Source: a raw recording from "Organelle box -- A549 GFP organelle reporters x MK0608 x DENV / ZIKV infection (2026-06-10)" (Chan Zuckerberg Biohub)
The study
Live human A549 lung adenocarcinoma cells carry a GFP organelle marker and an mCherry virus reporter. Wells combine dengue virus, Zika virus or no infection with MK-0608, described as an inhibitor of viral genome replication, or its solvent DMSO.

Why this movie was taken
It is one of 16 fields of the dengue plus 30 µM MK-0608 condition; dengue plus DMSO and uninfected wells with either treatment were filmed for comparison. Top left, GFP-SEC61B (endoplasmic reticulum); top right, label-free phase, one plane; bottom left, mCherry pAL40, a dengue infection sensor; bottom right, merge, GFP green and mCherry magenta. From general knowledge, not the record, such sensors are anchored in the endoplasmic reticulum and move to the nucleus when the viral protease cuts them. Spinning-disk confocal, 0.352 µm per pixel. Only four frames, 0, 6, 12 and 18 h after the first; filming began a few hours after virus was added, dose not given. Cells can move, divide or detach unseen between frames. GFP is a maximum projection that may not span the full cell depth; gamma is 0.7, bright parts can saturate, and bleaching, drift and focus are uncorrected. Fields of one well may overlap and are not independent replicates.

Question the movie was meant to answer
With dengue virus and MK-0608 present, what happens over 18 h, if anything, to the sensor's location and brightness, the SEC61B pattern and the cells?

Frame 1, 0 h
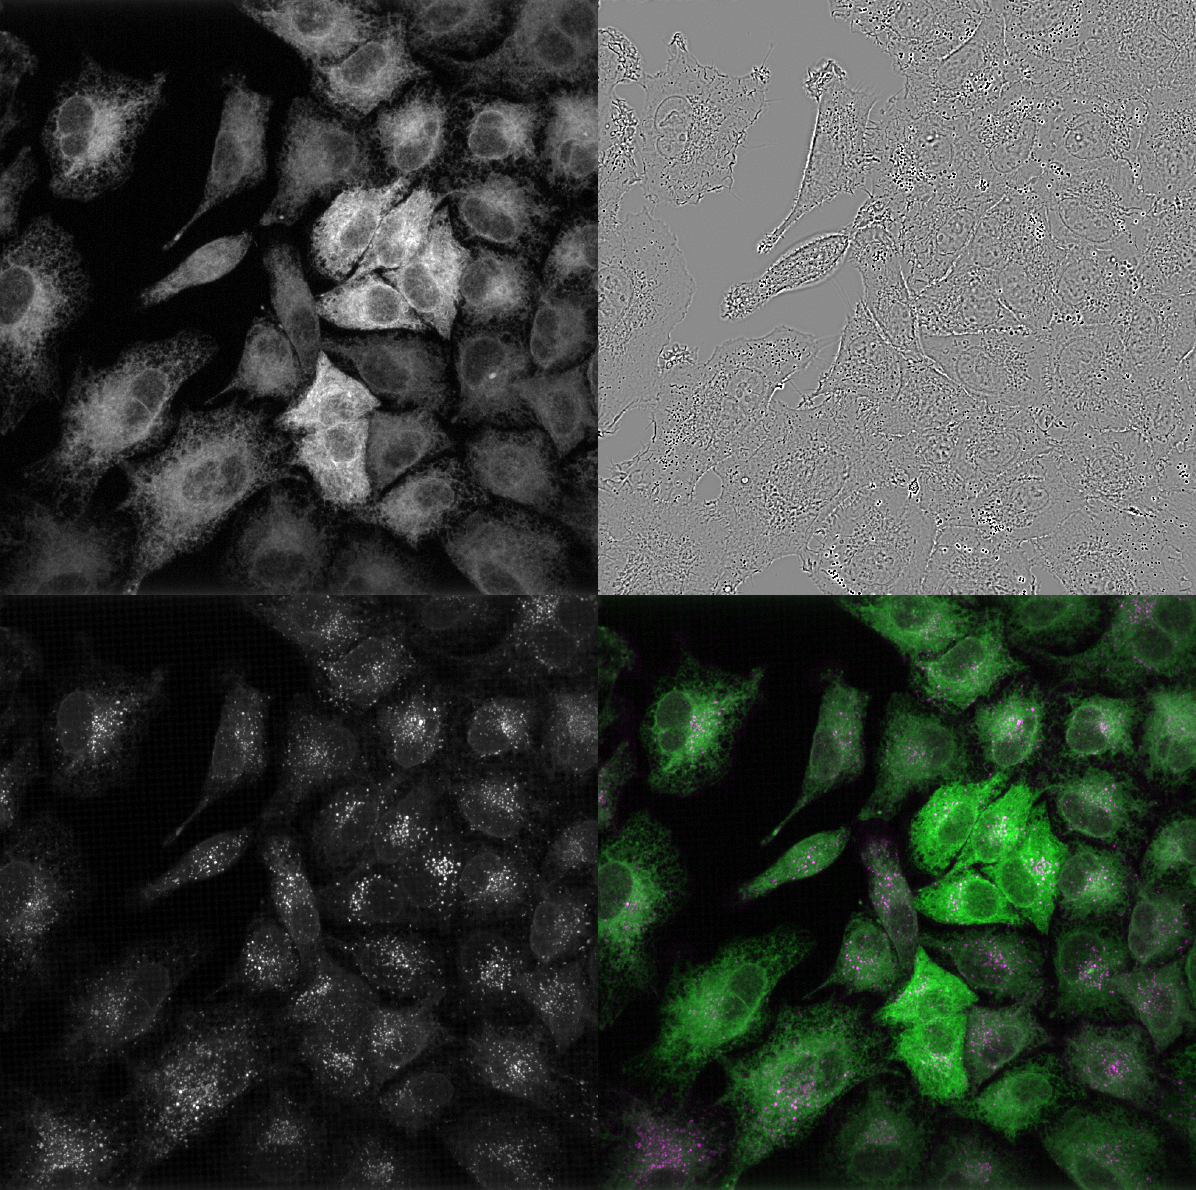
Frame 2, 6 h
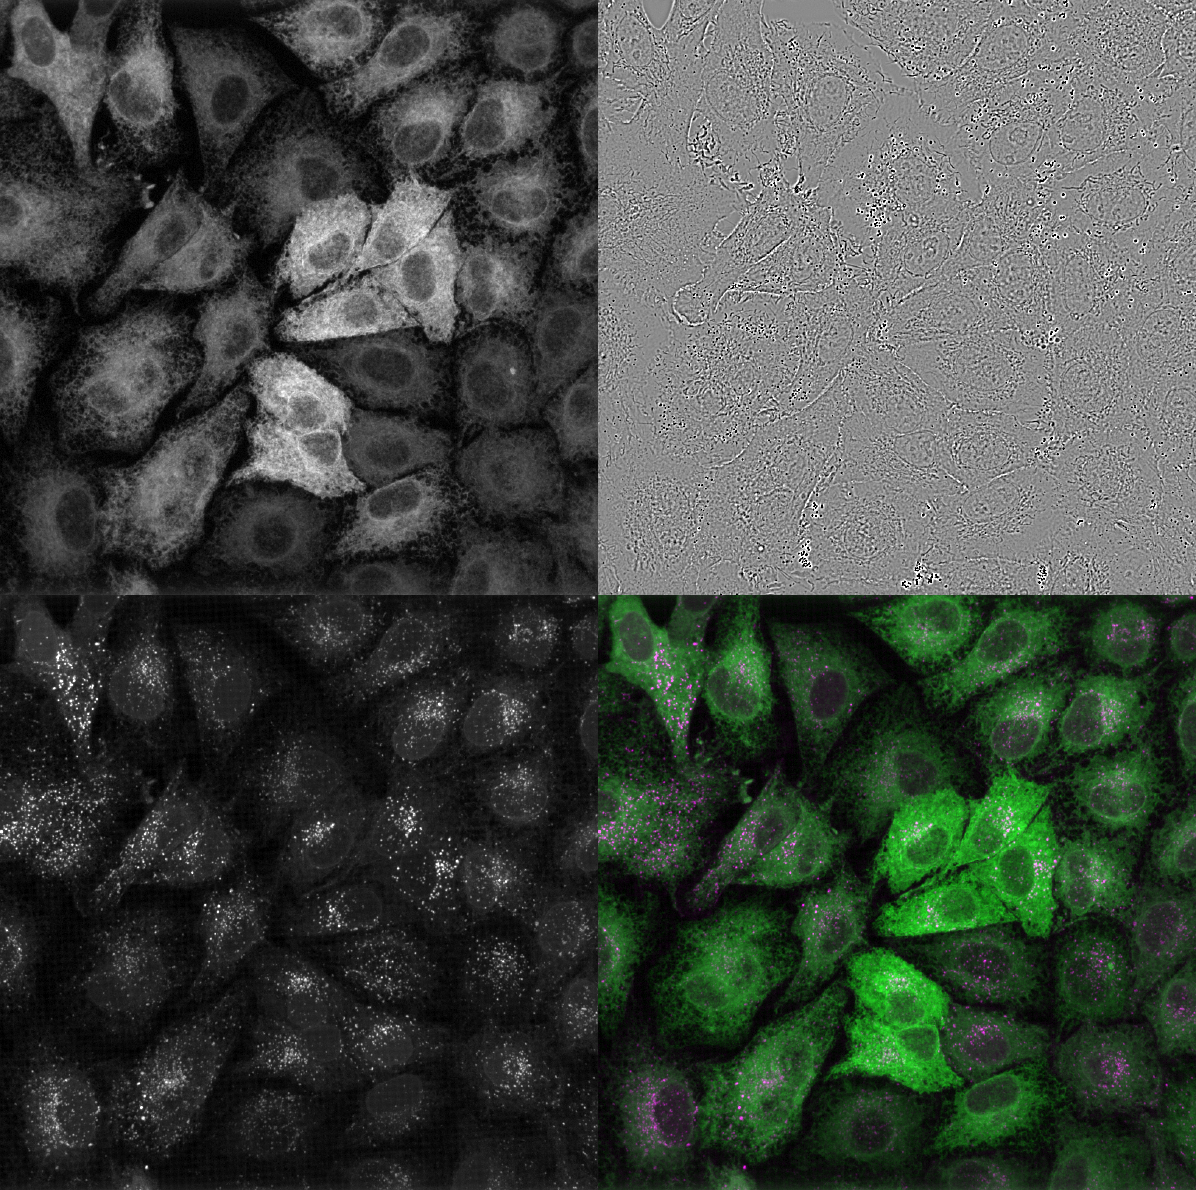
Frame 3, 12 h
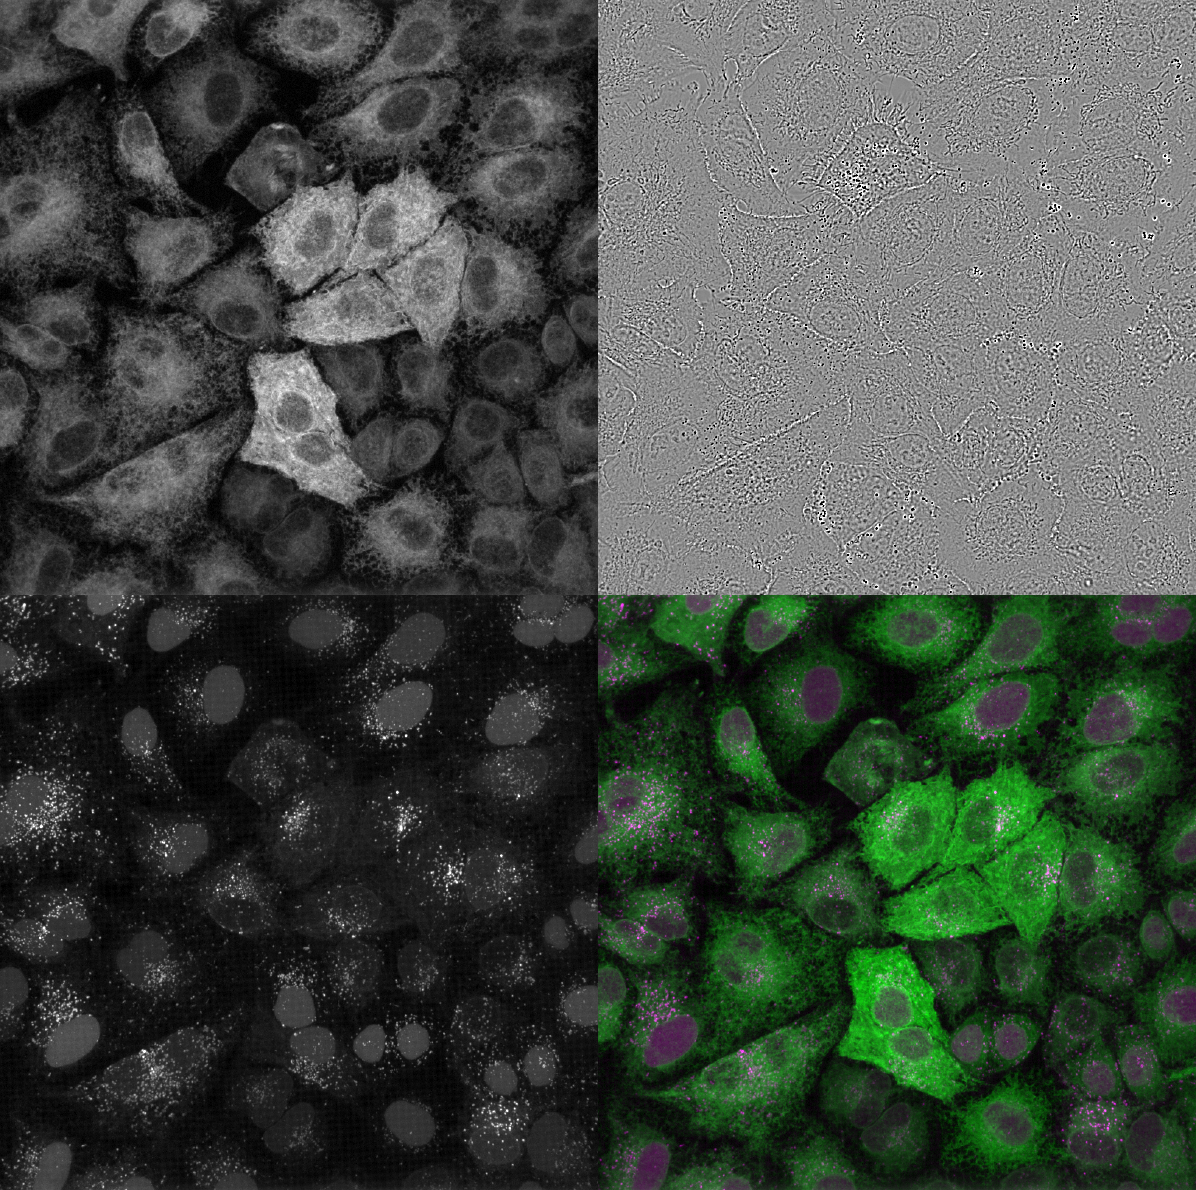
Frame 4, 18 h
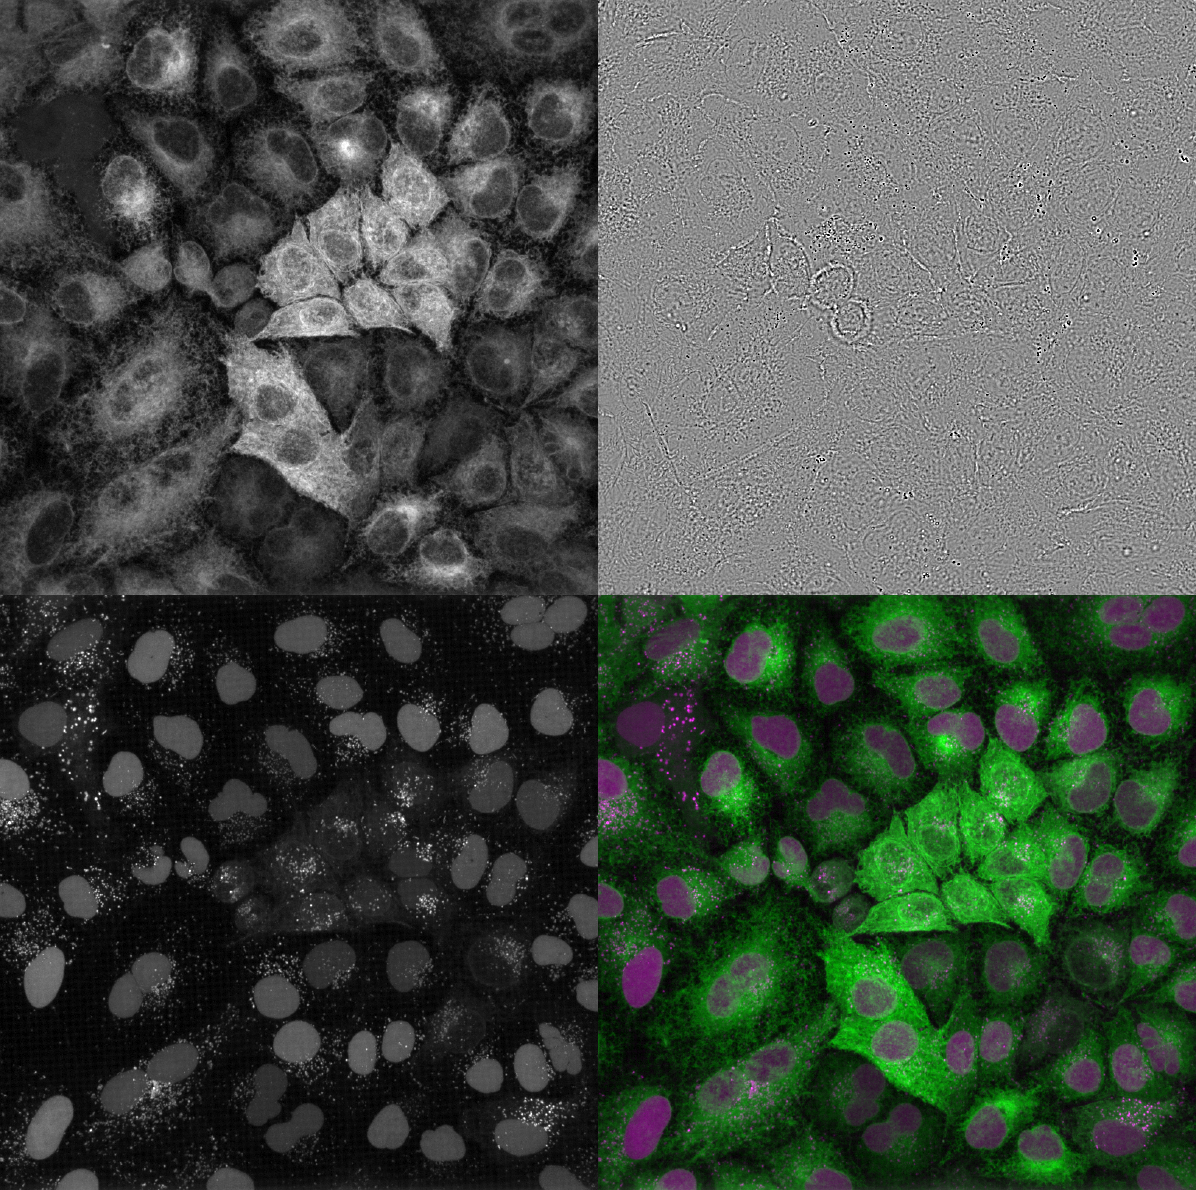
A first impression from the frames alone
A probable clone stays largely sensor-negative while almost every neighbour converts. The four SEC61B-bright cells and their probable daughters keep cytoplasmic mCherry haze and puncta, with no strong nuclear fill, at a time when most cells around them have filled nuclei. The nearby bright pair converts by 12 h, so high SEC61B alone does not explain the difference. The sensor is present, because haze and puncta are visible, so absent expression does not explain it either. Inference: a heritable state is possible, such as low virus entry, an antiviral state, stronger drug activation of MK-0608 or a poorly cleaved sensor. Simple escape from infection remains the plainest alternative. A faint fill in two daughters suggests that some may only be late.

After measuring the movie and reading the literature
One bright cell family reports dengue infection late
In one dengue-infected field given an antiviral, all eight cells of a probable family with a bright ER label still had little infection sensor in their nuclei at 18 hours, against 5 of 58 other cells, and a second bright group of four elsewhere in the well was similarly late; whether inheritance, position or chance caused this is untested.

First, what is missing. Cause is untested: lineage cannot be tracked across six-hour gaps, no viral protein was stained, and the evidence is two groups of cells in one well.

An ER-anchored dengue sensor should enter the nucleus after the viral protease cuts it. In this field most nuclei are unfilled at 6 h and filled at 18 h. Sensor timing in the DMSO field is earlier: its 6 h nuclear median (0.089) is near this field's 12 h median (0.106). That suggests delay by the drug, but rests on one DMSO field. The uninfected drug field shows no such filling.

Four cells with a very bright ER label stay together and become eight between 12 and 18 h. At 18 h, 8 of 8 are below 0.085, against 5 of 58 others. Their sensor haze starts similar to that of other cells and persists, so the sensor is present. They were unfilled at 12 h, before dividing, so division did not empty them. The equally bright pair below fills.

Two corrections. The group is late, not refractory: its ratio rises from 0.98 to 1.36, and 7 of 8 cells exceed the uninfected 95th percentile of 1.05, although one of 26 or more uninfected nuclei can reach 2.27. And it is not a lone island: 3 of 12 other nuclei within 60 µm are also low, and at 12 h so were 13 of 44 others.

Another field, D_1_1, has two bright cells becoming four: three below the cut-off and one weak, against 3 of 43 others. The other two drug fields have no comparable group. By family, 2 of 3 bright groups are late.

I favour ordinary correlation in infection timing among neighbours and relatives (about 50%). It is clear in the main field without the group and in the DMSO field, but not significant in three other drug fields (p=0.07-0.22), nor at 12 h here, and crowding predicts nothing. Those results are why I go no higher. A heritable delaying state is about 25%; my estimate for its full novel form is 20%. Bright SEC61B is not a general cause.

Maximum projection may make compact cells look brighter, but does not explain low nuclear sensor beside filled nuclei. The nearest opened paper, PMC9910831, shows transiently heritable interferon responses, not infection timing; PMC9640912 has a similar sensor. NS3 and dsRNA staining and reinfection of sorted clones would decide.

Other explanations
1. Heritable state that delays infection or protease build-up (entry, antiviral state, drug activation), about 25%. For: 11 of 12 cells in two groups below the cut-off; founders (4 and 2) already separate at 0 h; equal starting haze. Against: 1 of 3 bright groups converts on time; neighbours outside the family are late too; kinship untracked; only two groups.

2. Chance plus selection: a striking cluster picked from one field, with founders not related, about 10%. For: post hoc choice, 13 of 44 others low at 12 h. Against: 8 of 8 low at 18 h and a second group.

3. High GFP-SEC61B slows cleavage or replication, about 8%. For: 2 of 3 very bright groups late. Against: the bright pair fills; brightness does not predict lateness across cells (rho -0.18 to +0.15 in four drug fields at 18 h, none significant; +0.40, p=0.02 and +0.23, p=0.12 in DMSO).

4. Poorly cleaved sensor in the family, about 5%. For: haze stays. Against: 7 of 8 ratios rise above the uninfected 95th percentile.

5. Mitosis empties nuclei, about 1%. Against: 4 of 4 founders unfilled at 12 h before dividing; small filled pairs elsewhere.

6. Focus, shading, projection or saturation, about 1%. Against: bright nuclei beside the group, flat background.

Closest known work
Nearest opened: PMC9910831 (passages): fluctuation tests show transiently heritable interferon responder fates, and a density effect, in mouse fibroblasts. Same: heritable differences in response to a virus-like stimulus. Differs: interferon production, not infection timing; no dengue sensor or drug.

PMC9640912 (opened at passages): ER-anchored, protease-cleaved nuclear dengue reporter filmed in U2OS cells, signal from about 8 h. Same: sensor type, live single cells. Differs: no drug; the passages read do not treat sister cells.

PMC13307960 (not opened, abstract): heritable expression states shape innate response in macrophage clones; no virus.

PMC10374626 (not opened, abstract): cell state predicts HSV-1 progress; not lineage.

PMC4862633 (not opened, abstract): 7DMA (MK-0608) against Zika; no single-cell timing.

Left as new: two bright groups late together in dengue sensor conversion under this drug, as a description; heritability is not shown.

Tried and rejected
Crowding: no correlation in other cells, though the group is itself tighter (3-nearest-neighbour 18 v 24 µm), so shielding in a tight colony stays open. SEC61B level as a general predictor: no significant negative correlation. Low sensor expression: starting haze similar. Mitotic reset: contradicted at 12 h. The eight-cell neighbourhood permutation (p=0.0002) treats relatives as independent and is not relied on.

Projection and excerpting: GFP is a maximum projection, so compact, thick cells can look brighter; that could affect the label 'bright family', not the sensor difference. The record does not state how the mCherry plane was made. Overlying haze or puncta would raise nuclear values, not hide a fill; a nucleus outside the imaged depth could be missed, but in the group nuclear outlines are visible in the mCherry panel. Four frames could miss a transient fill. The field was chosen for this group.

Not run: kinship tracking, viral antigen, family-level statistics, second DMSO field (limit of five movies reached), and the other 12 D1 fields, not offered.

